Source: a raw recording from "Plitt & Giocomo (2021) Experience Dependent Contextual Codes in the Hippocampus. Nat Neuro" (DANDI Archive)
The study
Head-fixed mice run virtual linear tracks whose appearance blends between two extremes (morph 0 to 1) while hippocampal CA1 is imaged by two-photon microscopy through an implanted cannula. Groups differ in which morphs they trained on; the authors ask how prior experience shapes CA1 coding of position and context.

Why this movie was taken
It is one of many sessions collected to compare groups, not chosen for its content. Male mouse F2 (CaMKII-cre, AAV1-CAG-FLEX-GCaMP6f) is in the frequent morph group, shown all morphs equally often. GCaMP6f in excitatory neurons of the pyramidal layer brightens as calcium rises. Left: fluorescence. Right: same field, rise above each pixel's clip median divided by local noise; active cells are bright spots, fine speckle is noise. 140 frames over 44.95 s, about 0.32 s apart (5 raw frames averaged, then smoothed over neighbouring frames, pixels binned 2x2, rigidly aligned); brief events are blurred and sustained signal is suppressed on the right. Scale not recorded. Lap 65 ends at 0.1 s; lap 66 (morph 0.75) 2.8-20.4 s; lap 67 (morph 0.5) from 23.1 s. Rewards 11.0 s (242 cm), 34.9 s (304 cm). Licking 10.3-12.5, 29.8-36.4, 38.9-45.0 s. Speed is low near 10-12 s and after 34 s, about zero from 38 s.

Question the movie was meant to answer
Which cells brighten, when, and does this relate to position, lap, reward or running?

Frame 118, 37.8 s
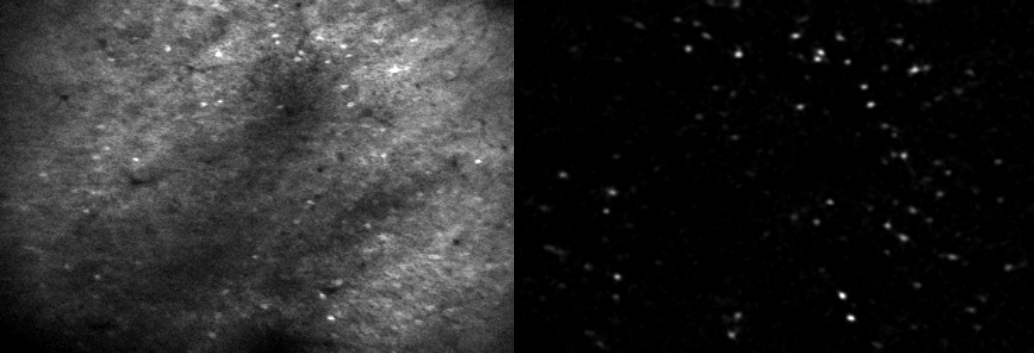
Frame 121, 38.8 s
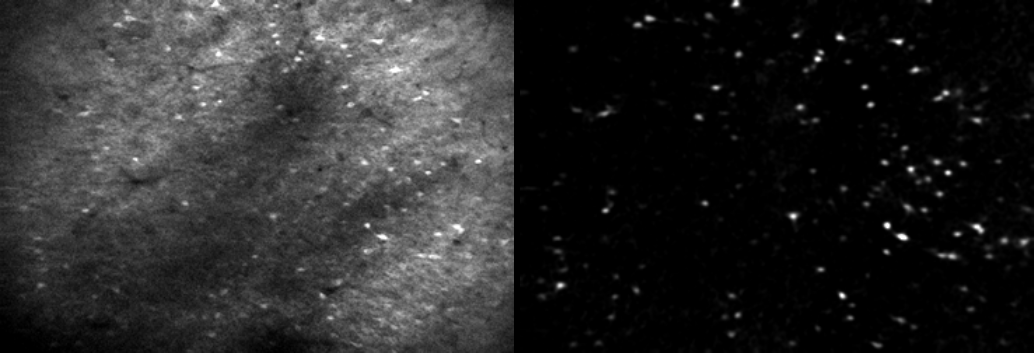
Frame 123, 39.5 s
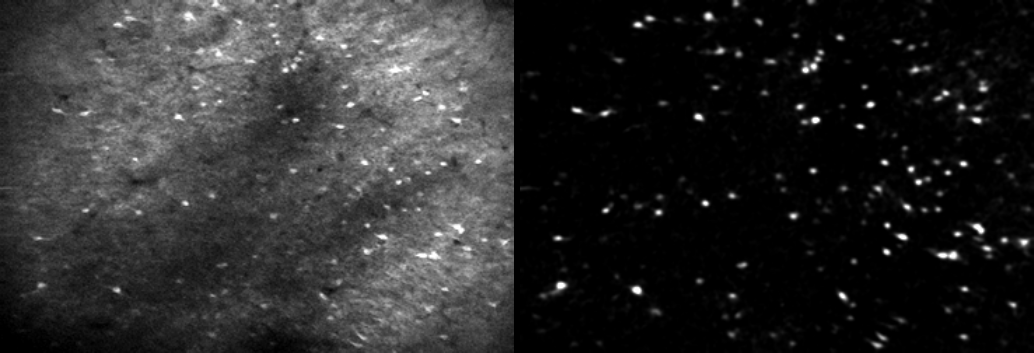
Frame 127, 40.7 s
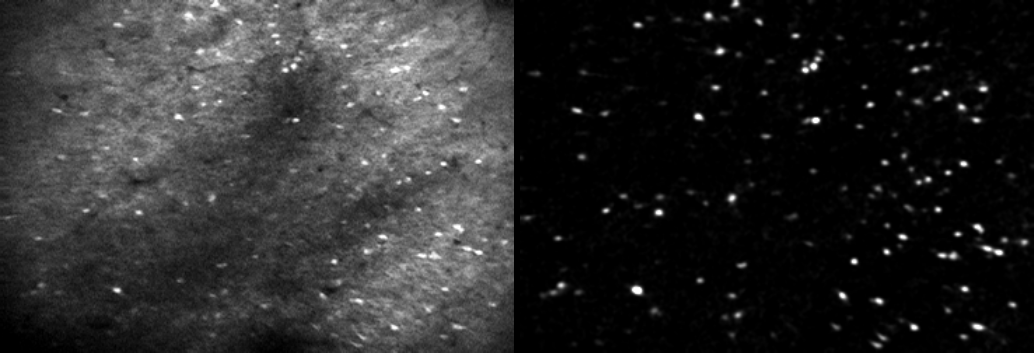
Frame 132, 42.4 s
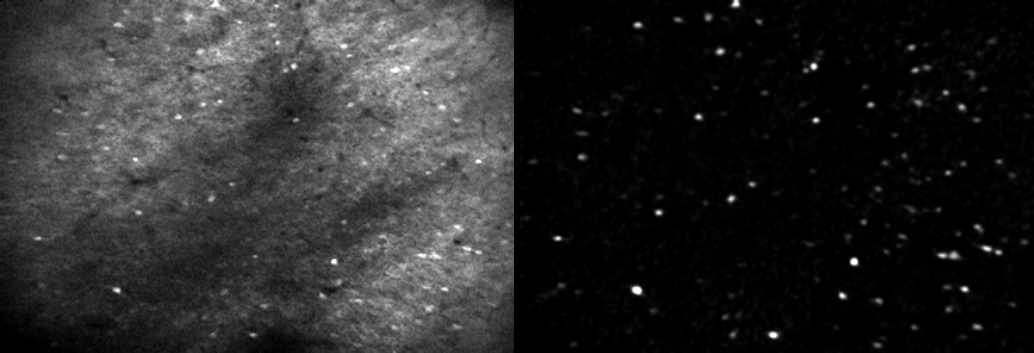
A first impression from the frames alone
Recruitment builds in steps over seconds during a stop, then lapses while the stop continues. Seen: cells accumulate from 36.9 s, with a broad step at 39.1 s, many stay bright to about 41 s, then most dim together while the mouse is still and licking. A single ripple lasts a fraction of a second, so holding calcium this high for seconds needs repeated bursts with overlapping members or prolonged firing (established kinetics plus inference). The decline without any reported behavioural change points to a hidden variable, such as arousal, ripple rate or end of reward consumption.

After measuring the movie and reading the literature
Many hippocampal cells light up during a stop
In one recording, about a second after a mouse on a virtual track came to a full halt, and about when it resumed licking, dozens of spots that are probably memory-area neurons brightened nearly together and mostly faded more slowly than usual, over about four seconds, while it stayed still.

Three tests this claim needs could not be run: full-rate deconvolution, field potential or face video, and a second long stop. Cause and mechanism are untested; what follows describes one event in one mouse.

After its reward at 34.9 s the mouse slowed to about 3 cm/s, stopped licking at 36.4 s, halted by about 38 s at 311 cm and licked again from 38.9 s, still to the clip's end (record). Activity reached its clip minimum at 36.5 s, then rose: 56 of 98 strong spots switched on between 38.5 and 39.5 s, and 90 of 756 were active at 39.5 s against a median of 27. The synchrony exceeds shuffled limits by the largest margin in the six movies. It is one step on a weak ramp, not a proven staircase. It shows in plain fluorescence; dark structures stay in place and focus, although masked texture correlated slightly less.

The brightening faded slowly. Matched for amplitude, 78 of 106 transients outlasted controls (1.26 against 0.89 s), but only 44 of 106 were beyond the usual 90th percentile. Within the same cells at similar amplitude the test is too small (7 of 9, p=0.13). Only 17 of 106 re-brightened after their peak, 13 by a stricter count that is close to controls. Thus the first reader's inference is half supported: prolonged firing is favoured, repeated bursts are not seen, and one intense burst with slow indicator decay remains possible. Averaging could hide bursts closer than about half a second; it affects controls equally, so it does not explain the longer fading.

The decline is gradual and staggered, so no sudden hidden switch is needed. Nor was behaviour featureless: the step coincides, within blur, with renewed licking. Yet only 1 of 15 other lick onsets shows a comparable rank, so licking alone does not explain it. Arousal transitions raise CA1 place-cell firing in immobile mice, whereas ripples favour quiet immobility (PMC13400744, nearest paper opened); imaged synchronous events in immobility coincide with ripples about a third of the time (PMC9640218). Which operated here is unknown.

I do not claim a stop-specific ensemble: selection by maximum explains the low overlap. Slow windows in other movies disagree, two of five raised. Slow fading is not unique: a ten-transient running window in F5_316 is slower. The source paper was not found. This is a clear single example of a known kind of event, with only its duration possibly new.

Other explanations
1) One intense burst plus slow indicator decay (25%): supported by the shortage of re-brightening and by larger stop transients; against, 78 of 106 longer at matched amplitude across cells and onsets spread over about 2 s. Not excluded. 2) Axial shift or motion (3%): against, stable dark structures, shift, sharpness; pixels rising 3.9%, falling 1.5% (controls 1.4-2.4% and 1.1-2.6%); for, the masked-texture correlation dip. 3) Display/median normalisation (<2%): brightening is present in the left fluorescence panel. 4) Viral calcium microwave (3%): against, no front (planar R2 0.04, neighbour onset p=0.09, clustering p=0.28), and none seen with conditional CaMKII-Cre expression (PMC11265795); for, weak y-trend and diffuse upper-right signal +2.4 SD. 5) Ordinary position/reward code: 0 of 86 members overlap cells active near 311 cm on the previous lap or at either reward, but spots were picked by their maximum, which biases overlap down; members' activity elsewhere, 13-18%, is ordinary. A distinct ensemble is not shown; two laps of different morph cannot define place fields.

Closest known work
Nearest: PMC13400744 (opened): head-fixed mice, CA1 silicon probes; in immobility, whisker-motion/arousal transitions raise in-field place-cell firing about 1.7-fold, and ripples occur mostly in quiet immobility (0.18 vs 0.05 Hz). Same: CA1 population firing changes with hidden state during a stop. Differs: electrophysiology, imposed stops; the passages read show no seconds-long recruitment of tens of imaged cells. PMC9640218 (opened): two-photon GCaMP6f CA1 with electrodes; synchronous calcium events in immobility, 35% coinciding with ripples. Same: synchronous immobility events. Differs: detected in short windows; no seconds-long plateau in the passages read. PMC11265795 (opened): travelling viral microwaves, unlike this event. PMC12517686 (abstract only): about 25 ms CA1 synchrony in novelty. Left as new: at most the slow fading of one event; both papers were read only in passages.

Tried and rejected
Wave or sequence: no x-order (rho -0.01), no plane; weak uncorrected y-trend (rho 0.24, p=0.02). Stop-specific ensemble: 8% of members active earlier against 61% of others is a selection effect. Repeated bursts in most cells: not found (17 of 106). Uniqueness of slow fading: the event windows are the slowest of 28 in this movie (1.29 s), but one 10-transient window in F5_316 is slower (1.85 s, running) and F5_315 reaches 1.26 s (n=10). Licking as trigger: 1 of 15 other onsets at or above the 95th percentile. Reward as trigger: 2 of 10. Focus, saturation: not supported. Discrete steps: deconvolution bumps at 37.5, 38.5-38.8 and 39.8 s may be noise or binning. Searches with nothing closer: checks. Processing check: five-frame averaging and 1-2-1 smoothing blur all events alike by about half a second, so cannot make this event selectively longer, but could hide separate bursts and make staggered onsets look joint within that blur. Rigid alignment cannot brighten scattered cells. The single plane cannot exclude small axial shift. The excerpt ends during the stop, so whether activity returned is unknown, and windows near its end truncate slow decays.

